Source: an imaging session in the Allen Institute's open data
# Twin inputs and one long rest: glutamate on dendrites in mouse visual cortex

Two spots in a mouse's visual cortex, 8 µm apart, flashed with glutamate together again and again. A third spot midway between them kept its own schedule. About two minutes into the recording, the two partners began to grow much more active, while their neighbours carried on as before. The simplest explanation is that one axon supplied both.

Such twins were rare. Among 74 sites of glutamate release, three pairs were this tightly coupled, and one of those may be a single terminal. The other sites were largely independent, even when they preferred the same stimulus. They also shared a weak common fluctuation, which grew during one long rest and shrank when the mouse stirred. This session therefore shows two ways in which excitatory inputs come to act together: a strong, local one that probably reflects wiring, and a weak, widespread one that follows the state of the animal.

## The system and the experiment

A cortical neuron collects thousands of excitatory synapses on its dendrites. Each releases glutamate, with some probability, when its axon fires. A fluorescent glutamate sensor on the cell's surface thus reports what other neurons are sending. The sensor used here, iGluSnFR4s, is known to rise within 2 ms and fade over about 150 ms (Aggarwal and colleagues, Nature Methods, 2025).

A fast two-photon microscope followed five stretches of dendrite for 352 seconds in the primary visual cortex of an awake, head-fixed, four-month-old male mouse. They lay 111 µm deep, near the top of layer 2/3. The dendrites bear spines and probably belong to pyramidal cells, but whether they come from one cell is unknown. A "site" below is a spot of release about a micrometre across, usually presumed to be one synapse. Signals are percentages above each site's baseline fluorescence, and differences between them are given in points.

The mouse had no task and was free to walk on a wheel. It saw full-contrast gratings drifting in eight directions at two cycles per second, each for two seconds, with about one second between them. The recording holds 92 grating trials and 11 blank trials.

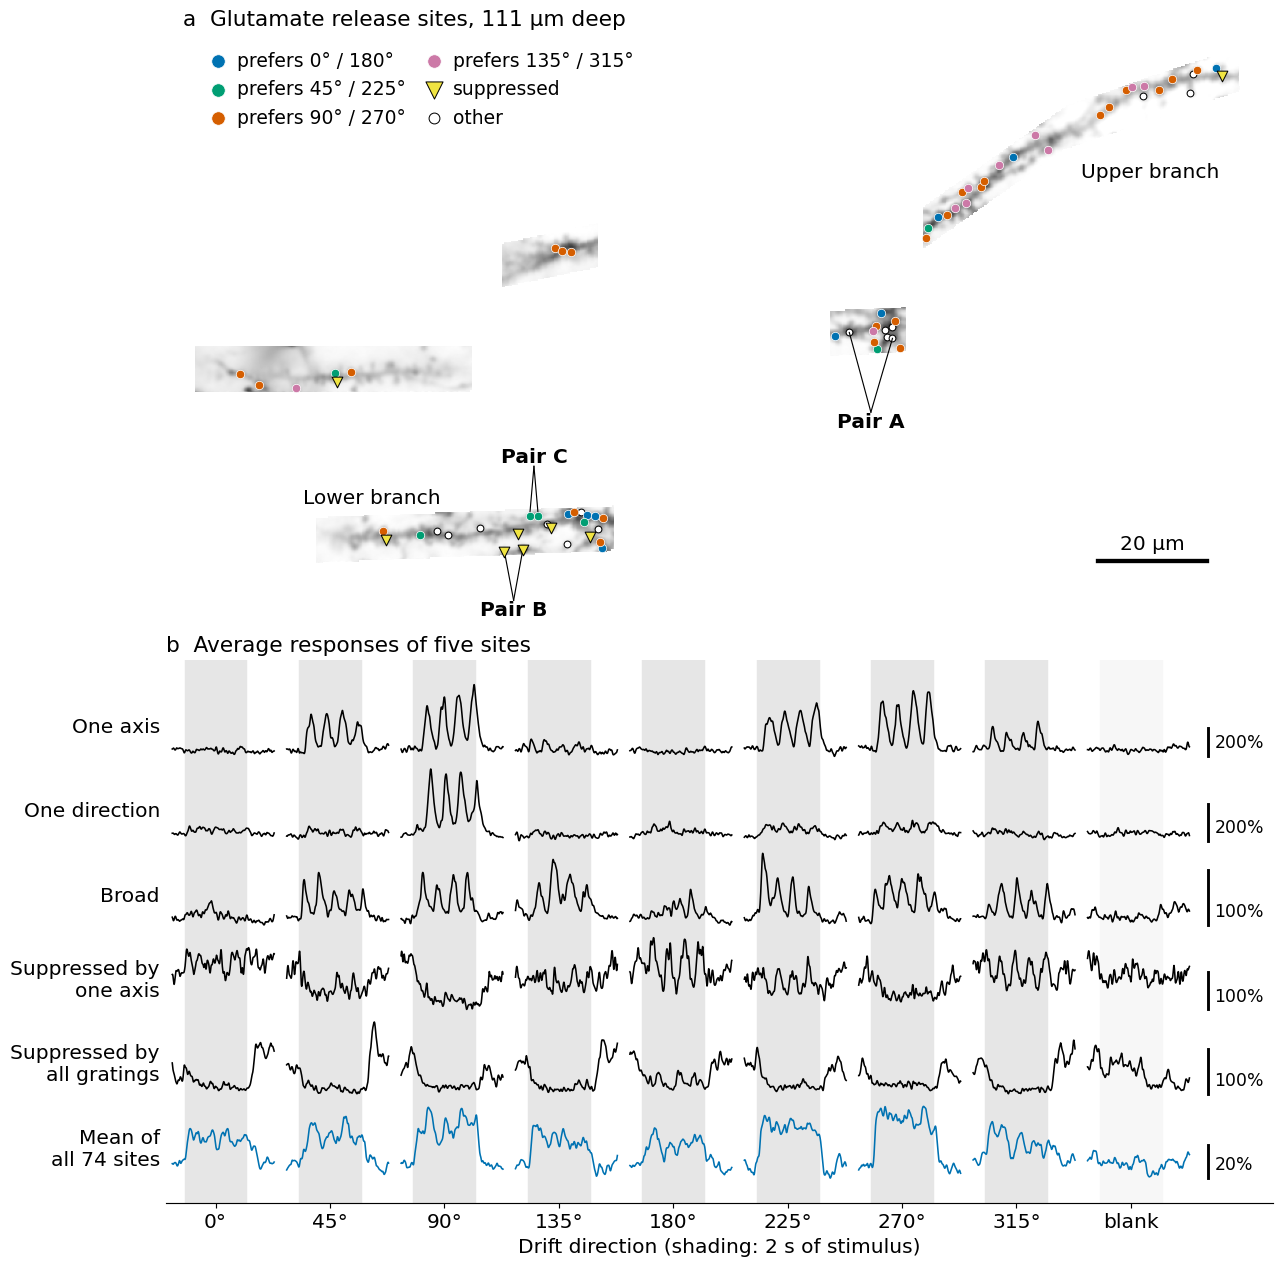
The sites gave varied answers to the same gratings (first figure). Gratings excited 56 on average and suppressed 8, and 63 of the 74 distinguished between directions. Among the 53 tuned sites with a clear excitatory preference, the best grating raised the signal by a median of 48 points, measured on trials not used to choose it. The grating at right angles typically gave a quarter as much. Thirteen sites responded at least three times more to one direction than to its reverse. Together the sites identified the direction on 91 of 92 held-out trials. That much is expected of visual cortex. The findings below concern how these inputs relate to each other.

## 1. A few sites have a twin

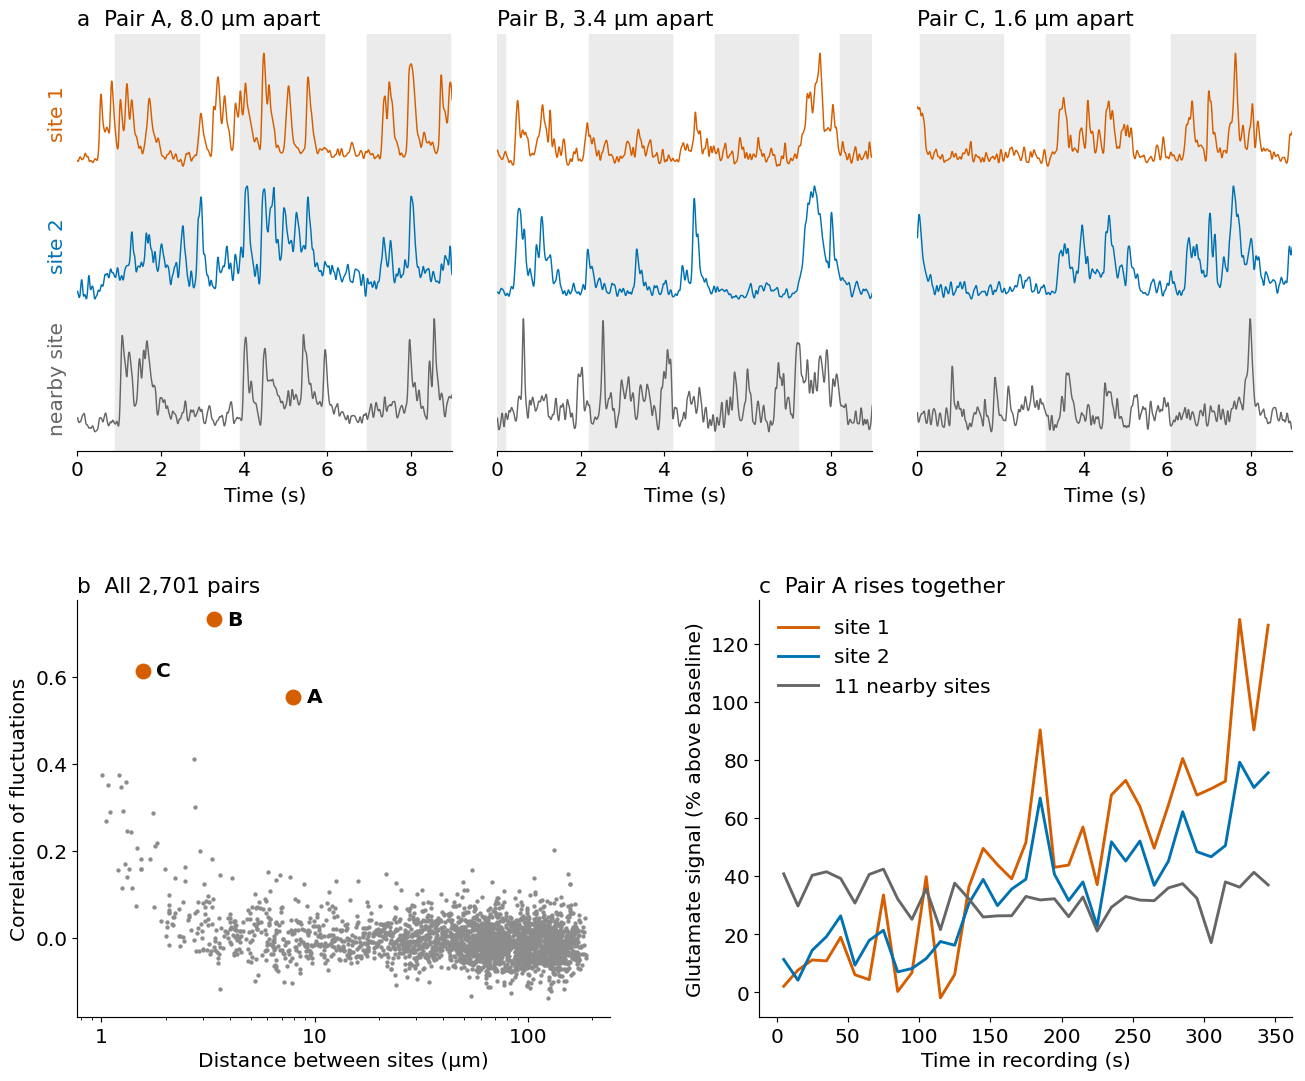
Two sites can resemble each other simply because they like the same grating. A stricter test is whether they fluctuate together once their average visual responses, and the signal common to all sites, are set aside. By this measure almost all pairs were strangers (second figure, b). The 286 pairs lying 2 to 10 µm apart had a median correlation of 0.01, or 0.07 with the common signal left in. None of the 2,386 more distant pairs exceeded about 0.2. Similar tuning did not help: 80 distant pairs with closely matching direction preferences had a median of zero.

Three pairs stood out. Pair A, 8.0 µm apart, had a correlation of 0.55. Pair B, 3.4 µm apart, reached 0.73, and pair C, 1.6 µm apart, reached 0.61. A fourth was borderline at 0.41. In each pair, the shared fluctuations lined up to within 10 ms. The three carried different messages. Pair A was only weakly tuned, pair B was suppressed by every grating, and pair C was sharply selective for one oblique orientation.

Movement does not explain the twins, because their correlations were nearly the same whether the mouse was still or moving. The two sites of pair C flank one small swelling, so they may be a single terminal seen twice. Spreading glutamate or blurred light is a poor explanation for pair A, where the site midway between the partners correlated with the more active one at only 0.02.

The probable mechanism is one axon releasing at two places. Anatomy allows it: in an electron-microscope reconstruction of layer 2/3 of mouse visual cortex, about 11% of connected pyramidal cell pairs were joined by more than one synapse, though typically tens of micrometres apart (Dorkenwald and colleagues, eLife, 2022). The present data do not show that both twins contact the same cell. Pairs B and C lie beside the main dendritic shaft, and could be on another dendrite or on an axon that itself carries the sensor.

Pair A also changed as a unit (second figure, c). Before and after the 130-second mark, its two sites averaged 11% then 68%, and 14% then 48%. Eleven neighbours went from 35% to 31%. The pair was still climbing at the end, as it would if one presynaptic cell were firing more and more. The cause is unknown. A few unrelated sites drifted up or down by similar amounts. The rise also began at about the time a second imaging beam slipped off its target, so excitation or injury by light cannot be excluded.

## 2. Many sites respond, but each is unreliable

The response to a grating was moderately concentrated. Each direction significantly excited 18 to 38 of the 74 sites. The seven strongest sites for a direction, about a tenth of the total, supplied 35% of the increase on held-out trials. Sites were found through their activity, so silent synapses are missing and the true input is probably sparser.

Large, abrupt flashes were uncommon. The median site produced between three and four per minute, while the busiest, one of pair A, produced 48. A typical flash rose by about 230 points and fell by half in about 90 ms. Roughly a tenth of these events may be noise. They are the large end of release and may often be bursts, so their rate is not a firing rate.

At a typical tuned site, the response to one cycle of the preferred grating had a standard deviation of 72% of its mean, including measurement noise. About one cycle in six yielded less than a quarter of the usual response. The 11 most strongly rhythmic sites were steadier, but still varied by about half their mean.

The twins hint at where this variability arises. If it came mainly from the chance release of vesicles, two terminals of one axon should vary separately. Instead, over half-second intervals, the sites of pair B rose and fell together with a correlation of 0.90, and those of pair A with 0.65. At this time scale, much of their variability probably lies in how often the sending cell fires. That conclusion may not generalise, because these pairs were noticed for their agreement.

## 3. The pooled input favours one axis

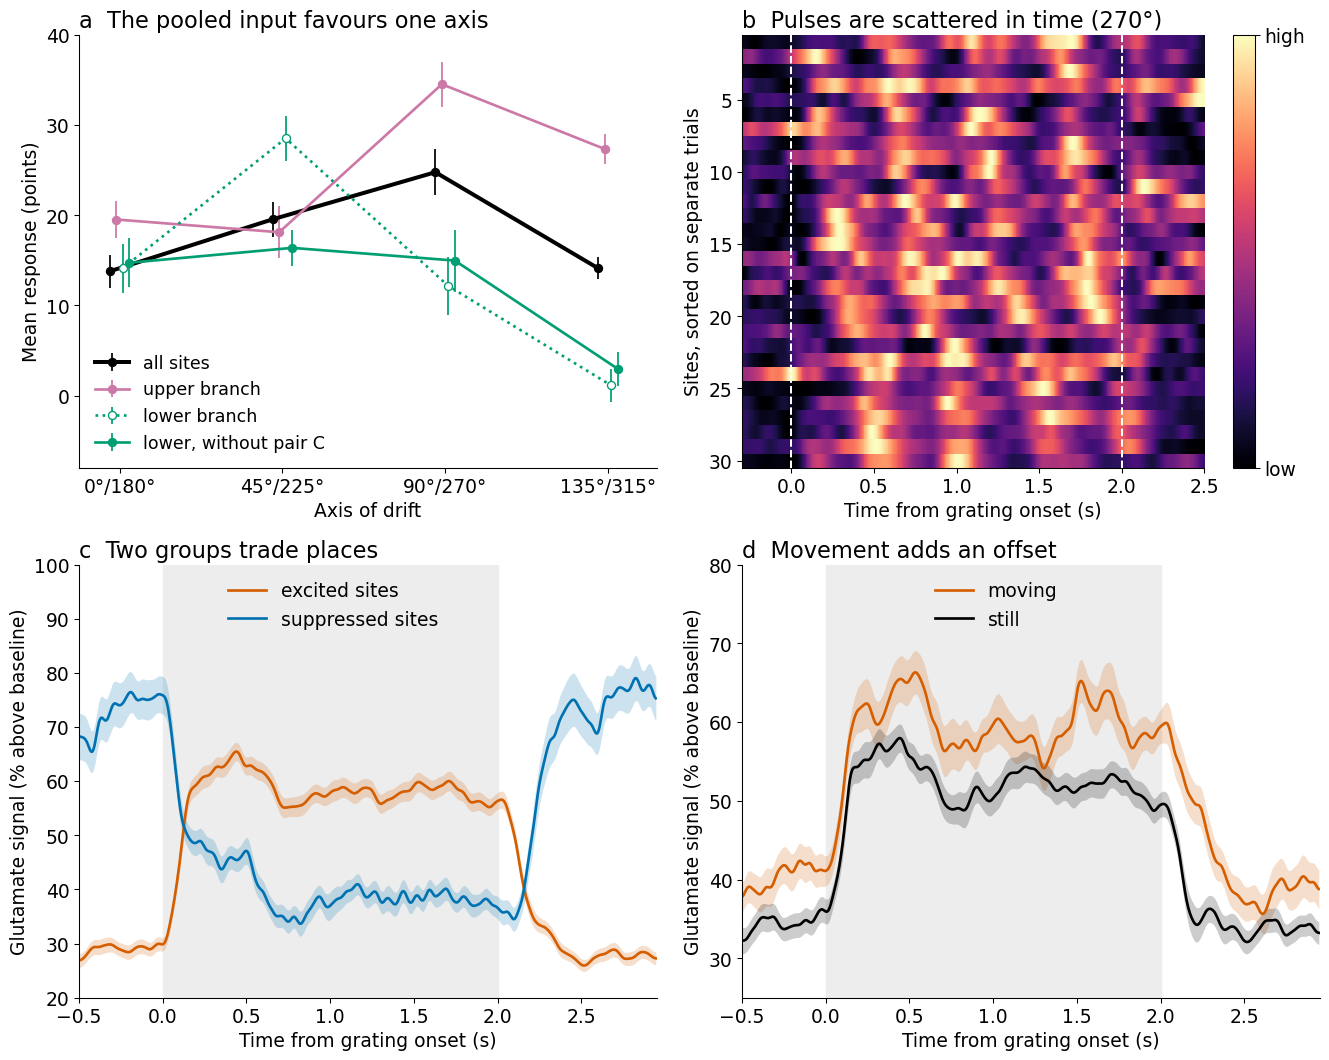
Of the 53 sites with a clear preference, 25 preferred drift along the axis labelled 90°/270°. The other three axes claimed 10, 8 and 10. Averaged over all sites, the favoured axis raised the signal by 25 points, against 14 for the axis at right angles (third figure, a; p < 0.001 against shuffled trials). Five strong sites supplied about two thirds of that gap. The bias held in both halves of the session and when the mouse was still. It was much weaker than the tuning of a typical single site.

The two best-sampled branches lay about 120 µm apart. The upper branch in the map peaked at 90°/270°. The lower branch peaked on an oblique axis, at 28 points, but owed that peak to pair C. Without the pair, it gained 15 or 16 points on three axes and 3 on the fourth. Its suppressed sites also pulled down the whole profile.

One difference remained: eight sites on the upper branch preferred the 135°/315° axis, and none on the lower branch did. This is weak evidence that branches select their inputs, since differences between the stretches were significant by some measures of preference and not by others. The branches may also belong to different cells.

A neuron receiving the whole mixture would get substantial excitation from every grating. If its firing is sharply tuned, the sharpening probably comes from its spike threshold, from inhibition, or from unequal synaptic strengths, none of which a glutamate signal reveals.

## 4. Inputs pulse at scattered times, which smooths their sum

Nearly every site, 70 of 74, followed the passing stripes with a rhythm locked to the grating. At strong sites, a two-second grating produced four distinct pulses. This is how cortical simple cells and thalamic relay cells behave: they fire when a light or dark bar crosses a particular part of their receptive field.

Different sites pulsed at different moments, and between them they covered the half-second cycle (third figure, b). Their sum kept only 22% of the rhythm it would have had if all had pulsed together. Random timing would have left 15%. The small excess was significant (p = 0.01), but it was clearest for one oblique direction and was not significant on the favoured axis. Each of the two main branches, with fewer sites to pool, kept about 40%.

The sending cells probably have receptive fields at slightly different positions, or opposite preferences for light and dark. Pooling such cells is the classical recipe for a complex cell, which signals orientation regardless of where the stripes fall. These dendrites hold the ingredients for that operation. Whether their parent cells perform it is a guess, since their output was not available.

## 5. Some excitatory inputs are turned down by gratings

Eight sites, 11% of the total, released less glutamate during gratings than just before them (third figure, c). Together they sat at 38% above baseline during a grating. They sat at 59% both in blank trials and before the first stimulus of the session. Five of the eight were individually lower during gratings than during blanks. The suppression persisted when the mouse was still, and neighbouring sites brightened at the same time, which argues against a general dimming of the tissue.

Three sites, including both members of pair B, were suppressed by all eight directions. The other five spared one direction or axis. One of these pulsed with gratings at 0° and 180° while its average level barely rose, and fell almost to baseline for the axis at right angles. Its selectivity came mostly from losing activity.

Suppression was as quick as excitation. It was half complete 90 ms after the grating appeared, while the excited sites were half risen at 100 ms. Recovery took longer, reaching halfway 230 ms after the grating ended. The group then rose to about 75%, though not reliably above its blank level (p = 0.23). Overall, these sites took away 16% of what the excited sites added. Six of the eight lay on or beside the lower branch.

Neurons suppressed by all high-contrast stimuli have long been reported at 1 to 5% of visual cells, and in mouse visual cortex many are inhibitory VIP interneurons (Millman and colleagues, eLife, 2020). The signal here is glutamate, so excitatory axons carry such a message too. The likely mechanism is a spontaneously active sending cell that is inhibited when a large grating drives the surrounding network. That cell could be in cortex or thalamus.

## 6. Walking adds a background of glutamate

The mouse moved for 21% of the recording, in short, uneven bouts. Movement raised the mean signal from 35% to 41% before a grating, and from 53% to 60% during it (third figure, d). The visual response itself was similar: 19 points on 24 moving trials and 18 points on 63 still trials. The difference had a standard error of 3 points, so a gain of a third could have been missed. Movement raised 24 sites and lowered 4, where chance would give about two of each. The overall rise survived allowance for slow drift and for residual displacement of the tissue.

Running is widely reported to amplify visual responses in cortical neurons. These inputs showed mainly an added background, as expected if many sending cells fired a little more regardless of the stimulus. Such a background could still amplify a neuron's output by bringing it closer to threshold. The bouts may also have been too brief to engage a full running state, and changes in blood volume could contribute to so small an offset.

The inputs gave no dependable warning of a walk. Across eight starts, the signal rose by 7 points in the preceding half second, which was within chance (p = 0.14). It was 8 points higher in the first second of movement (p = 0.03).

## 7. A long rest brings distant inputs into step

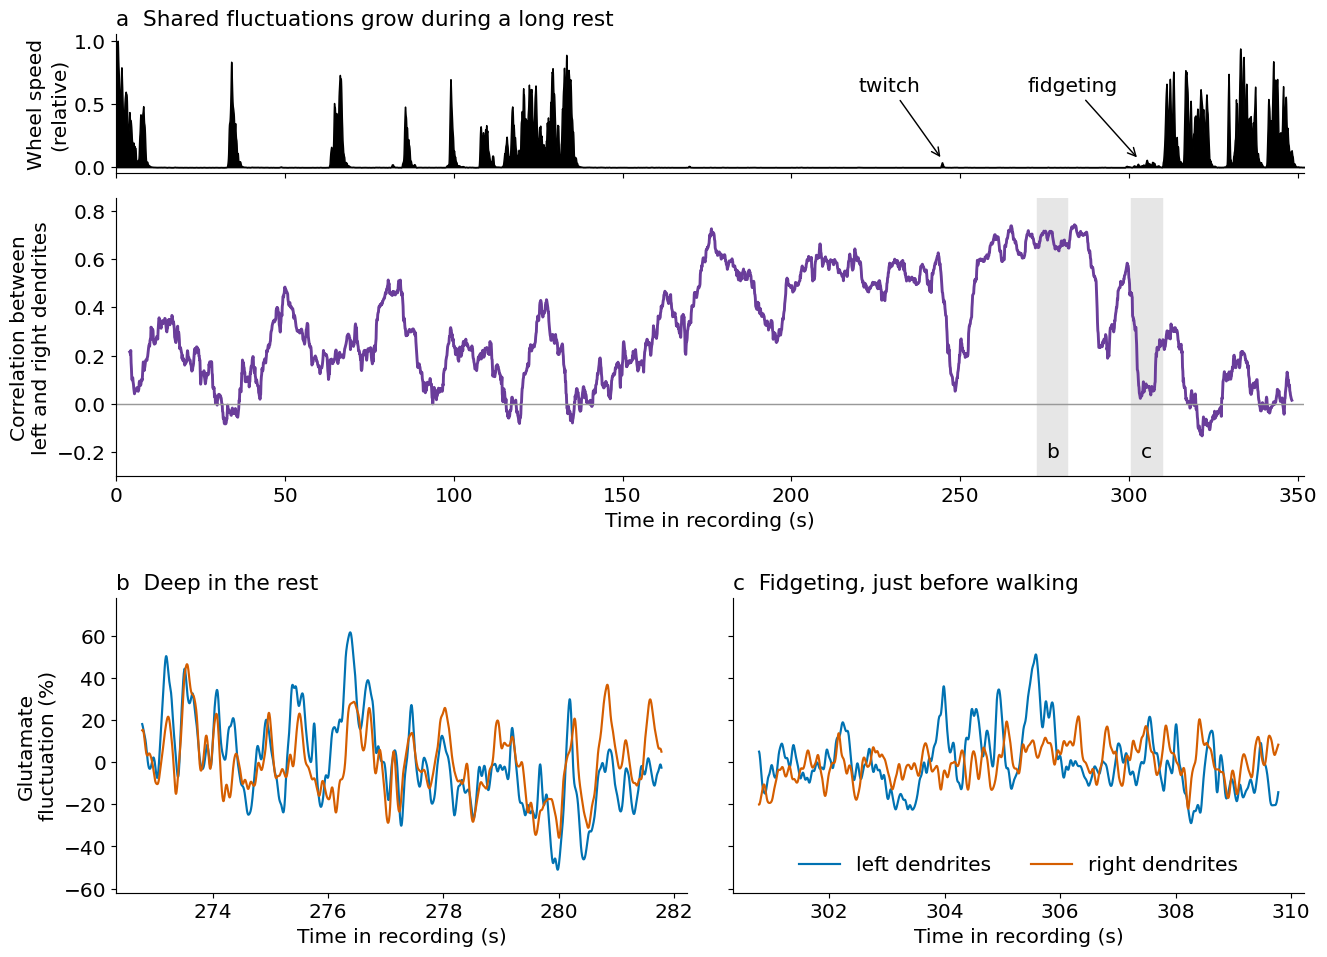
Midway through the session the mouse stopped walking for 174 seconds. The inputs changed character, but only after a delay (fourth figure). The measure here is the correlation between the pooled signals on the left and right of the field, about 100 µm apart, for fluctuations of 1 to 6 cycles per second that the average visual response does not explain.

During movement this correlation was 0.13. Earlier, shorter pauses averaged 0.25, with brief peaks near 0.5. In the first 30 seconds of the long rest it was only 0.19. For the following two minutes or so it averaged 0.54, where chance stays within 0.06 of zero. The two sides now surged and fell together in irregular waves. These appeared during gratings (0.53) and between them (0.57), and measured tissue motion explained 1% of them.

Single sites fluctuated no more than before. What changed was their timing, and only slightly: the average correlation between two sites on different stretches of dendrite rose from 0.02 to 0.06. That small change enlarged the swings of the pooled signal, which may include glutamate from unresolved synapses, from 6 points during movement to 9. A neuron with thousands of synapses would probably feel it more strongly. Visual responses were somewhat smaller in this state, 15 points against 21 on other still trials, yet the sites still identified the direction on every trial.

Even slight movements could mark a break in the pattern. Around one brief twitch of the wheel, the correlation went from 0.50 to 0.06 and back to 0.59 in successive eight-second windows. At the end of the rest, the mouse fidgeted for 11 seconds before it walked, and the correlation was already down to about 0.1. It stayed low afterwards, which rules out a steady decline of the preparation as the cause. The match to the wheel was imperfect, as some dips came with no movement and one smaller twitch had no clear effect.

Other work shows that slow cortical rhythms grow as arousal falls, and that the activity of noradrenaline and acetylcholine axons rises before walking begins. Acetylcholine activity then fades slowly after walking stops (Reimer and colleagues, Nature Communications, 2016). A gradual loss of that drive could explain the delayed synchrony, and its return could explain the collapse before the walk. This remains an interpretation of one long rest, with no pupil measurement to confirm it.

## What this session can and cannot say

All of this comes from six minutes in one mouse and a small, active sample of synapses. A second plane, 6 µm shallower, was usable for only the first 130 seconds and is excluded from the counts. Its 17 sites were mostly excited by gratings, eight preferred the same favoured axis, and none duplicated a site in the main plane. The cells also carried a voltage sensor, but no usable record of their firing was available.

The firmest results are the near independence of most sites, the tight coupling of a few, and the smoothing of rhythmic inputs in their sum. The change with rest is large but was seen once. It suggests that stillness is more than one state, and that inputs fall into step as it deepens.

